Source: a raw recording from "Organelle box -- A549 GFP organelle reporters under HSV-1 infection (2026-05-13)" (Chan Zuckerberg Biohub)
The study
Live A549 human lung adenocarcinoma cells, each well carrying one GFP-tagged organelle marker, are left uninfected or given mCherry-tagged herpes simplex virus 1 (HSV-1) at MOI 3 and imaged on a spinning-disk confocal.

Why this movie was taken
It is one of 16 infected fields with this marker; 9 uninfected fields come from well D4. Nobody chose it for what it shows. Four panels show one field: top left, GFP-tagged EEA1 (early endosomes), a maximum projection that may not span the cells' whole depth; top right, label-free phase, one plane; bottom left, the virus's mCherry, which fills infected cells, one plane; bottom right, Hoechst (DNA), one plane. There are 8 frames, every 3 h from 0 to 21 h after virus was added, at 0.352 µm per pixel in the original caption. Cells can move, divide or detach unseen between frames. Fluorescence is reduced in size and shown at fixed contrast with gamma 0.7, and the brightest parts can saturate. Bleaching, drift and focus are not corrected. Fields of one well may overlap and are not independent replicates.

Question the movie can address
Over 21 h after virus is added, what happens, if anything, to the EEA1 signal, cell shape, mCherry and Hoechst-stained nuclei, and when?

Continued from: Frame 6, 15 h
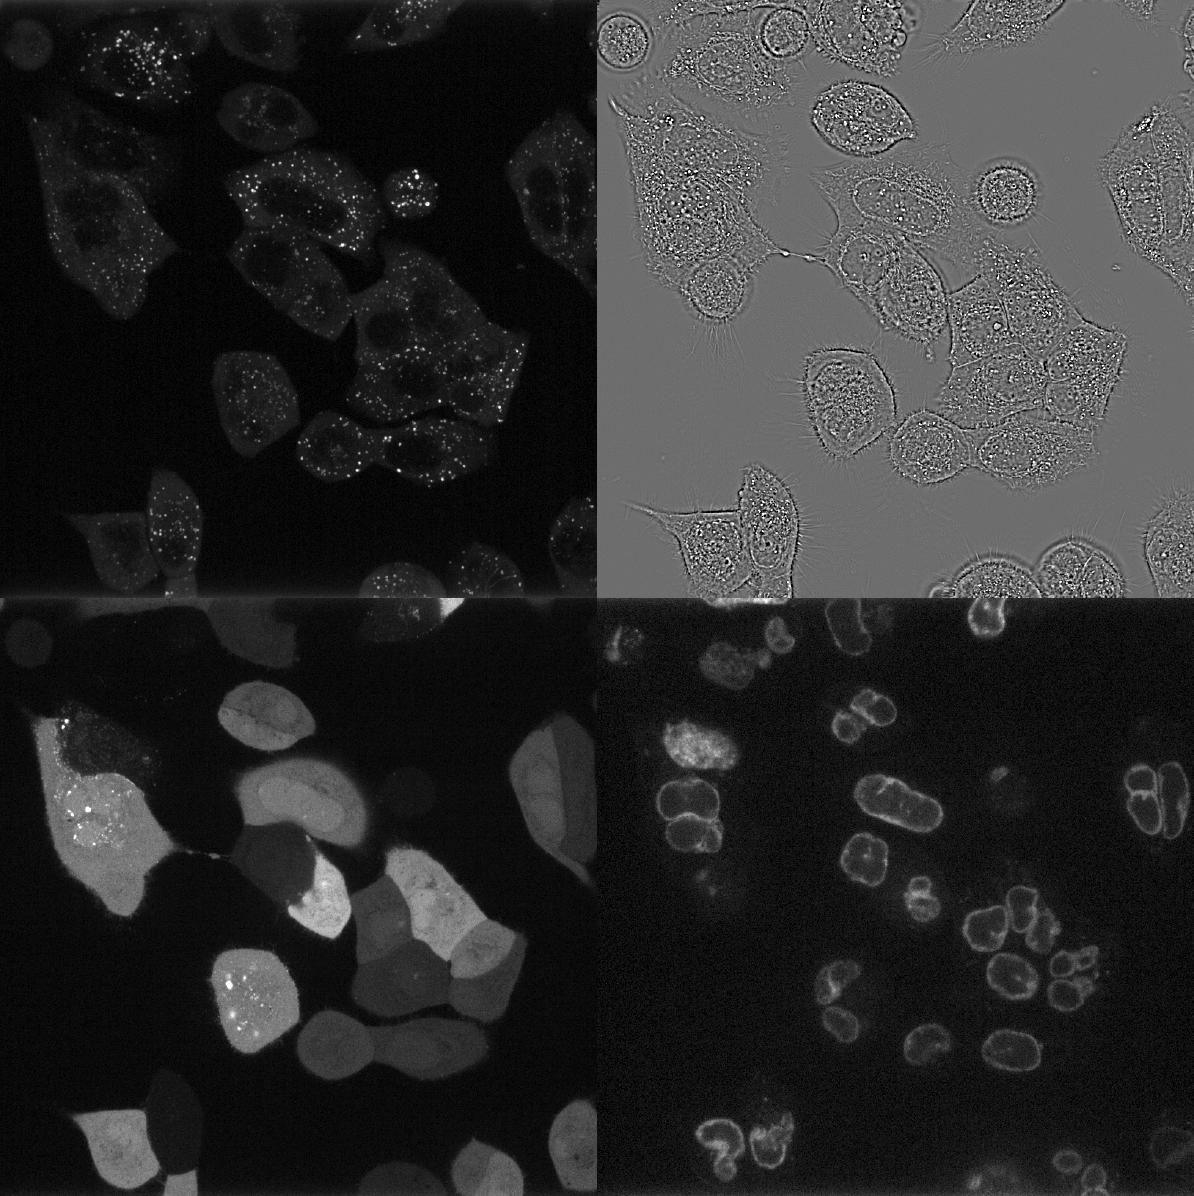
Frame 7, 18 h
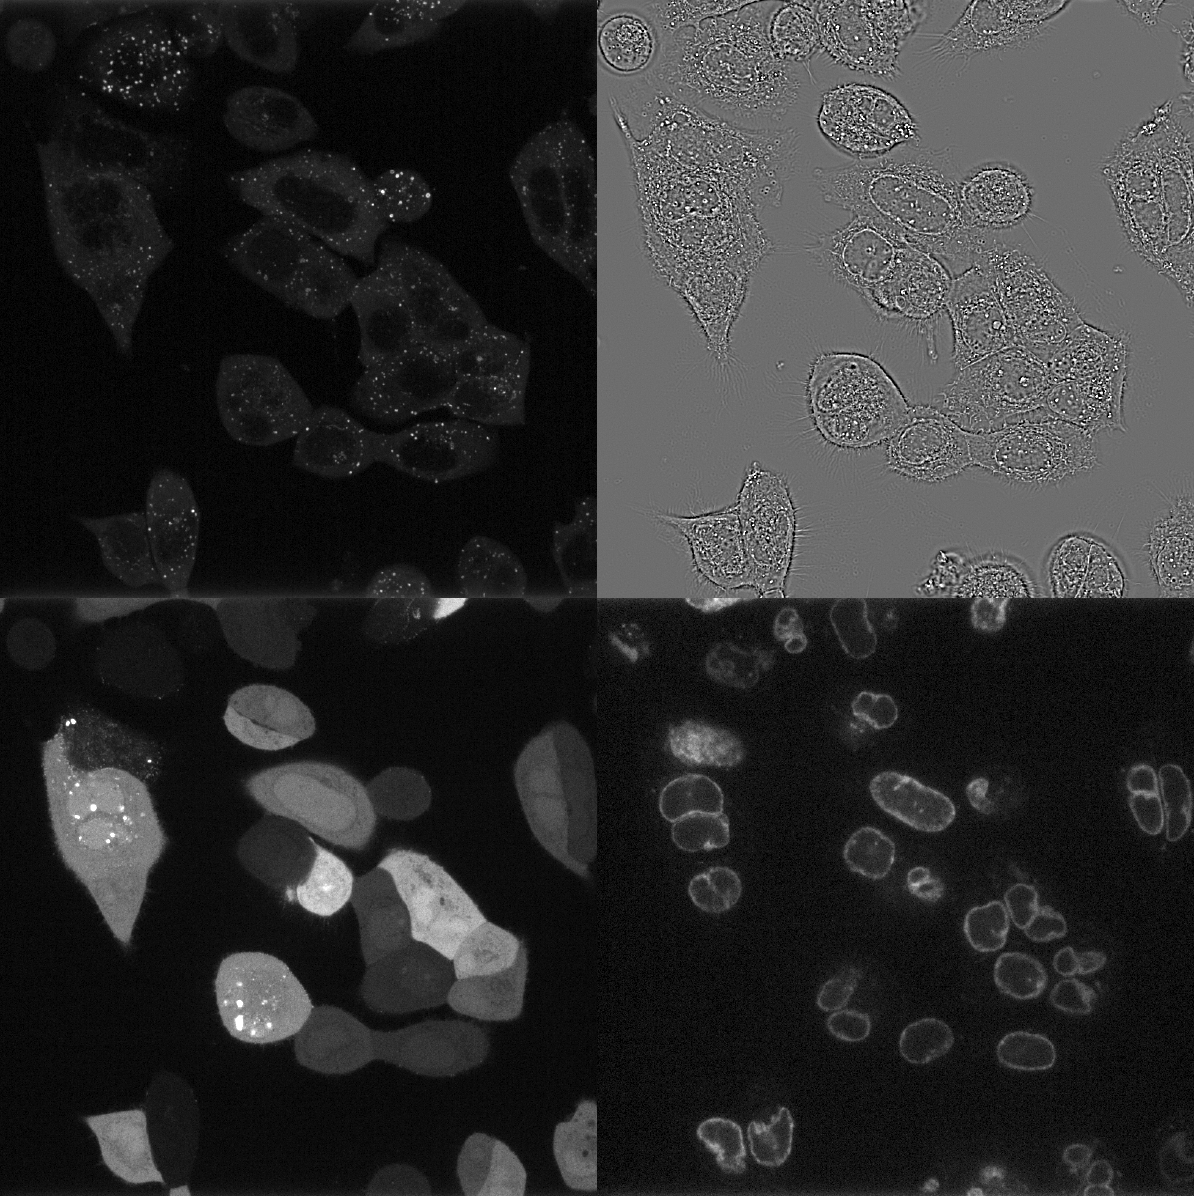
Bright EEA1 puncta are now collapsing in strongly mCherry-positive cells while diffuse EEA1 remains. In the large cell above the island's centre their signal drops about fivefold between 15 and 18 h, and in the oval and broad cells it roughly halves. EEA1 may be leaving endosomes as PI3P or Rab5 recruitment falters, since both are needed to recruit it in other cells (PMC12162657). Focus or spreading could contribute, but uninfected wells keep their puncta over the same imaging, and the small round, weakly positive cell beside the large one keeps bright ones.

The broad cell and the small cell below it remain closely joined at nearly equal mCherry. The small cell keeps its own body and a rimmed nucleus, now in focus in the tapered lower end, and the broad cell's foci have not entered it, so apposition is at least as likely as fusion. Sharp borders nearby show that fusion is not general.

mCherry now rises little in most positive cells, although the brightest ones climb further, and the round cell and one near the upper left gain it late. The oval cell's foci enlarge, while the broad cell's fine specks give way to fewer, larger ones, so coalescence is plausible again. The speckled neighbour's nucleus stays filled.

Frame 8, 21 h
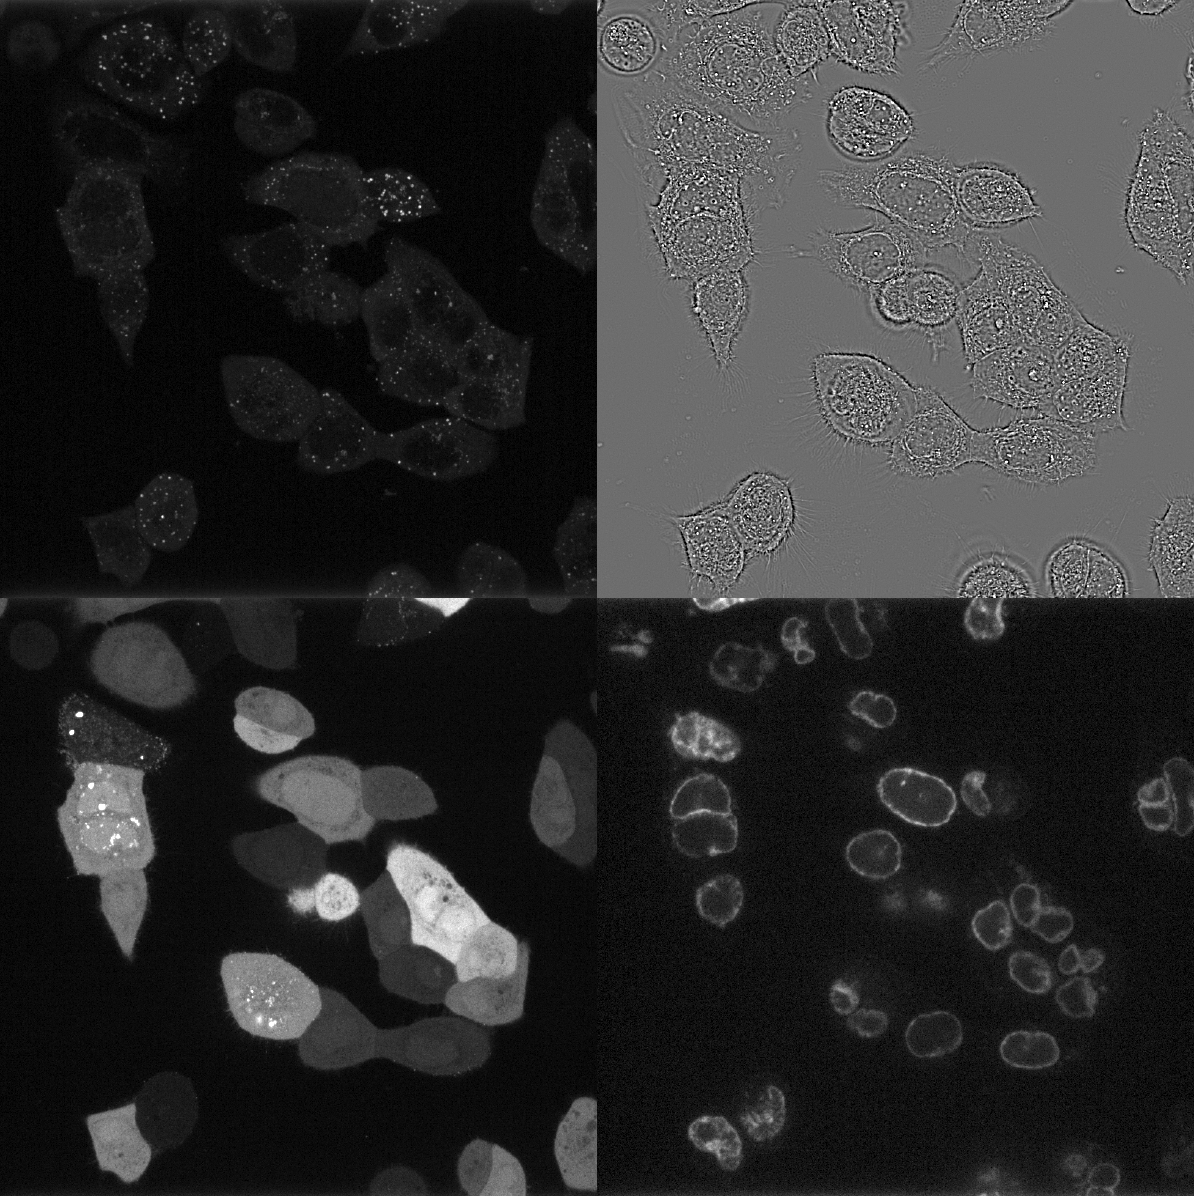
Infection is still maturing at different rates, and EEA1 loss tracks its stage. The upper-left cell has switched on strongly, and the small round cell has gained mCherry while respreading; both keep bright EEA1 puncta, though in the upper-left cell their signal falls by about 40% as mCherry rises and its nucleus becomes hollow and rimmed. Long-positive cells, such as the broad and oval cells, have almost none left. Bleaching is unlikely, because uninfected wells keep their puncta to 21 h; thickness and focus still contribute.

The small lower cell is set off from the broad cell by a neck, a phase outline and a slight mCherry step, so close apposition at similar brightness fits best.

The large cell's nucleus is now smoother and more evenly hollow. The intensely positive cell below it has contracted into a vacuole-pitted ball with a bulge that has its own outline and blurred Hoechst, perhaps a second cell or nucleus; the blur suggests lifting, possibly early death. The oval cell's largest foci have given way to smaller ones, against steady coalescence. The speckled neighbour's diffuse mCherry stays far below the broad cell's and only approaches that of weakly positive cells with hollow nuclei; its own filled nucleus is more coarsely clumped.

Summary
HSV-1 takes over A549 cells unevenly, with cell contraction first, then nuclear remodelling and loss of bright early endosomes at different times in different cells. At 0 h the cells form cohesive islands with many fine EEA1 puncta. Their footprint falls from about 69% of the field to 41% by 6 h and 31% by 21 h; some single cells respread from 9 h, but the island does not recover. EEA1 puncta become slightly coarser at 3–6 h, then dwindle from 9 h, their density falling about fivefold by 21 h. Long-positive cells lose them first and late starters keep bright ones. PI3P or Rab5 recruitment of EEA1 may be failing. mCherry is just detectable in one cell at 3 h, clear at 6 h, widespread by 9 h and strong by 12–15 h. Hollow nuclei with Hoechst at their rims rise from about 5% at 0 h to half at 9 h and 70% at 12 h. This fits viral replication compartments displacing host chromatin, as known from other work (PMC6832731), but no viral marker confirms it. Two pairs of neighbouring cells probably fuse early, becoming the broad cell (by 6 h) and the oval cell (by 9 h); most borders stay sharp. Most cells remain attached at 21 h, though one intensely positive cell has become a vacuole-pitted ball.

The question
The movie and its companion fields answer this largely. Contraction (3–6 h, mostly before detectable mCherry), coarser then lost EEA1 puncta (3–6 h, then 9–21 h), and hollow nuclei (mainly 9–12 h) are clear here. Two other infected fields also contract and lose EEA1 puncta, and one of these also checked for nuclei shows the hollowing. Three uninfected fields instead gain cell area and keep puncta with little or no loss, and two checked for nuclei stay mostly filled. That argues against bleaching or imaging stress. Each condition is one well, so inoculum or well effects remain possible, and contraction cannot be tied to infection of each cell. Hoechst also dims in uninfected wells, so its pattern, not its brightness, is informative. Cell thickness, focus and an incomplete projection still affect EEA1, and the speckled cell has dim EEA1 without strong mCherry. Three-hour gaps leave cell identities and fusions uncertain.

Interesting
1. The cell above the broad cell carries mCherry specks from 9 h and keeps a filled nucleus to 21 h, although its faint diffuse mCherry comes to approach that of weakly positive cells with hollow nuclei. It may hold a stalled infection or have taken up neighbours' debris or virus. The pattern is clear, the cause unknown. Stain ICP4, ICP8 and capsids, and test neighbour-derived material in co-culture.

2. Some weakly mCherry-positive cells have hollow nuclei, such as those in the cluster right of centre at 12–21 h, and cells contract before they show the reporter. Reporter level may therefore not measure replication stage; ploidy or viral dose could separate them. I am moderately sure. Stain ICP8 and measure viral genomes per cell by FISH.

3. The broad and oval cells, the two likely fusion products, are also the two mCherry-filled cells with the most intense mCherry foci, which change size and number without steady growth. The foci could be viral assemblies, reporter aggregates or degradative compartments, and the link with fusion may be chance. Image volumes every few minutes with a membrane marker, and use correlative electron microscopy with LAMP1 and capsid labels.

